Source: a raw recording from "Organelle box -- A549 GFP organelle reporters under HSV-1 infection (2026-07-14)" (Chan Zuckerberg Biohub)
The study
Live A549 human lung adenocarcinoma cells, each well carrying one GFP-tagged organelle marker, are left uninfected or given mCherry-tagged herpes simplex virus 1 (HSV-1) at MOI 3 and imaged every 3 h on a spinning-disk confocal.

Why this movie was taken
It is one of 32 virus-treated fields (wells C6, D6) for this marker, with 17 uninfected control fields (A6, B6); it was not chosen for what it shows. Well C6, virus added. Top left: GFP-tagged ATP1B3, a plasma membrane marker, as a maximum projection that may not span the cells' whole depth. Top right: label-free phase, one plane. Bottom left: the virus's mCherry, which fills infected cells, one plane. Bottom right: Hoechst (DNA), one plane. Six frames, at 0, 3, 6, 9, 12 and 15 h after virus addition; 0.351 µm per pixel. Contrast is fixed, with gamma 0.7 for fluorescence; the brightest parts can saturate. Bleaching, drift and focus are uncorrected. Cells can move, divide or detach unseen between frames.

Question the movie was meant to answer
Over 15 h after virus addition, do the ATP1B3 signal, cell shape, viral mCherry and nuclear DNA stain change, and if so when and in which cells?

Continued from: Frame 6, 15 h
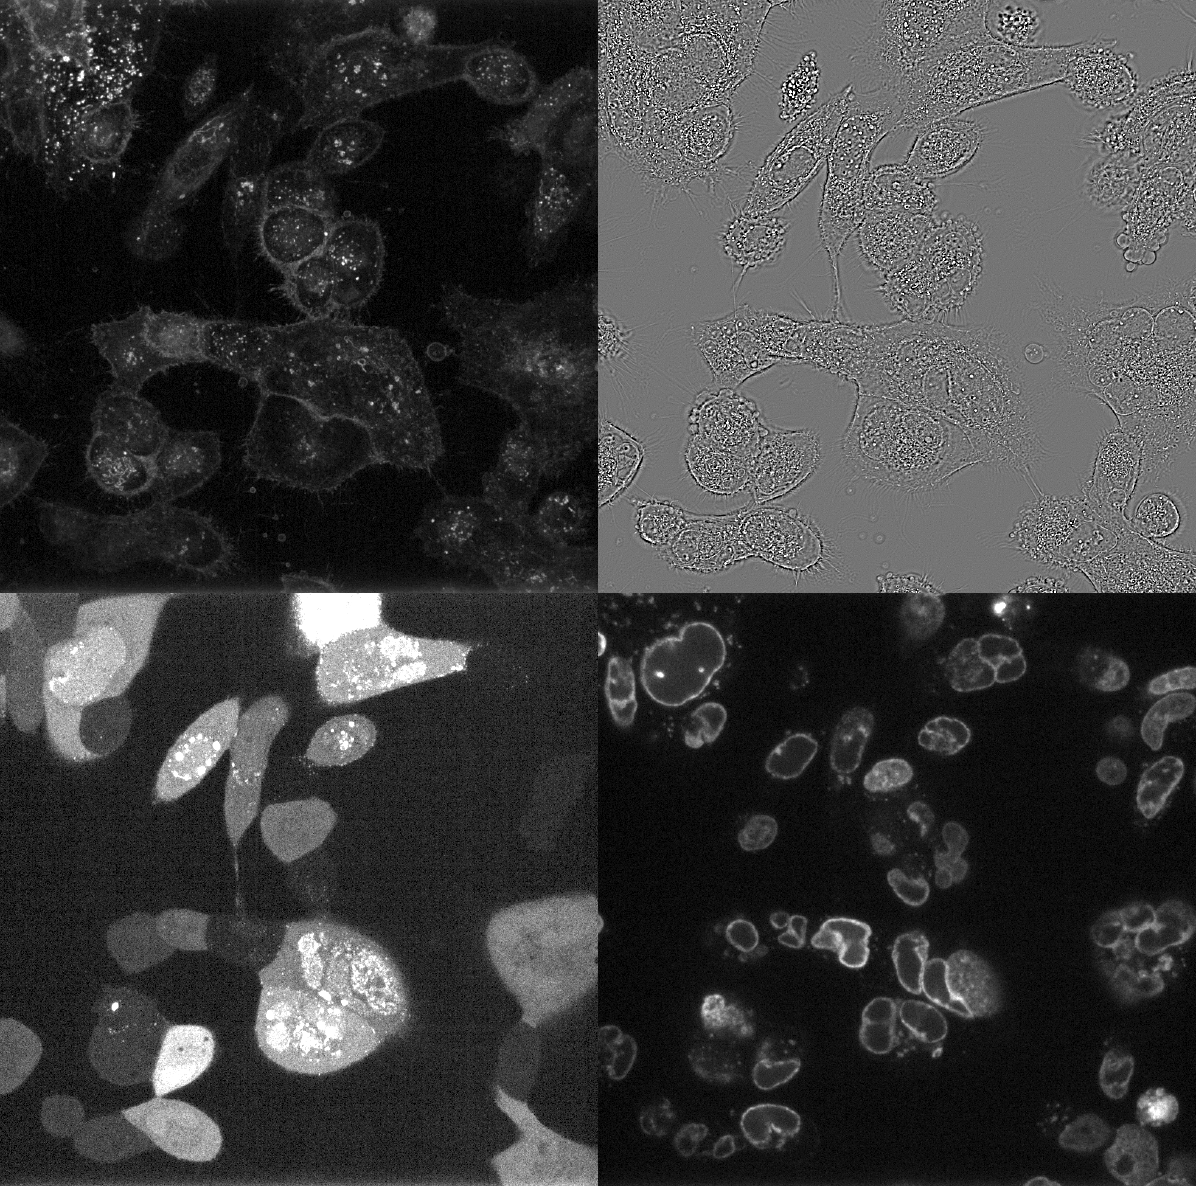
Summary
HSV-1 turns A549 nuclei into sites of viral gene expression and probably DNA replication, while the host sheet loses its cohesion and some infected cells merge. At 0 h the cells formed a nearly confluent layer with ATP1B3 at edges, contacts and puncta. Cells had begun rearranging by 3 h, and by 6 h many had pulled apart, including cells without detectable reporter. mCherry first appeared at 6 h, faintly and in three cells. It rose strongly in them by 9 h, reached at least sixteen cells by 12 h and well over twenty by 15 h. Timing differed between neighbours, probably through viral dose or cell state, with later spread possible. In many infected cells, DNA moved to the nuclear rim, leaving a dark interior, and several developed nuclear mCherry foci that grew or merged. Known HSV-1 replication compartments displace chromatin this way [PMC6832731], but no viral DNA or replication protein was labelled here. By 9 h the compact cell and its neighbour had probably fused, and a second merger followed by 12 h. By 15 h cells formed islands, some rounded and blebbed, and ATP1B3 was dimmer but still outlined many of them.

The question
Yes, all four readouts change, though causes are less certain cell by cell. Viral mCherry gives the clearest answer: absent at 0 and 3 h, first in the giant, upper-edge and compact lower-central cells at 6 h, then widespread at 12 and 15 h. DNA rimming is visible in the giant nucleus from 6 h and in many infected nuclei at 12 and 15 h, sometimes while reporter is faint. Hollow, rimmed nuclei were rare in three uninfected fields, though shifting focus obscures the onset. Cell cover stays near 95% until 6 h, then falls to about 70% at 15 h, while uninfected fields close their gaps. Retraction includes reporter-negative cells, so it follows virus addition but not detectable expression in each cell. ATP1B3 falls about 40% by 6 h and over 70% by 15 h, against about a quarter by 15 h in uninfected cells. Bleaching explains only part, and surface loss is incomplete. Whether cells lose the protein or thin and round up is not resolved.

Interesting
1. The compact cell gained a second nucleus and more than doubled in area between 6 and 9 h as the ATP1B3 border with its neighbour vanished, and reporter filled both. Nuclei in the large central cell, probably also merged, differ: at 15 h some are hollow while the right-hand one stays grainy despite abundant mCherry puncta. Fusion could carry viral proteins into cells whose nuclei are at an earlier stage. Moderate confidence, since overlap or engulfment could mimic it; image membranes in 3D every few minutes and label viral genomes and ICP8.

2. Infected cells show two reporter patterns. The cell beside the spindle cell gains large nuclear foci, whereas the lower cell of the lower-left pair becomes bright, with a clearly rimmed nucleus, without obvious foci. This could reflect infection stage, or differences in reporter recruitment. The difference is clear, its meaning uncertain; stain for ICP4, ICP8 and capsids and image more often.

3. ATP1B3 formed a tubular network in the barely positive central cell at 9 h, gone by 12 h as mCherry rose. Similar tubules appear in a virus-added field from another well at 9 and 12 h, but not in three uninfected fields at those times. They could be a temporary trafficking block or surface folds, here perhaps between merging cells. Low to moderate confidence from few cells; test with ER and endosome markers, surface labelling and z-stacks.

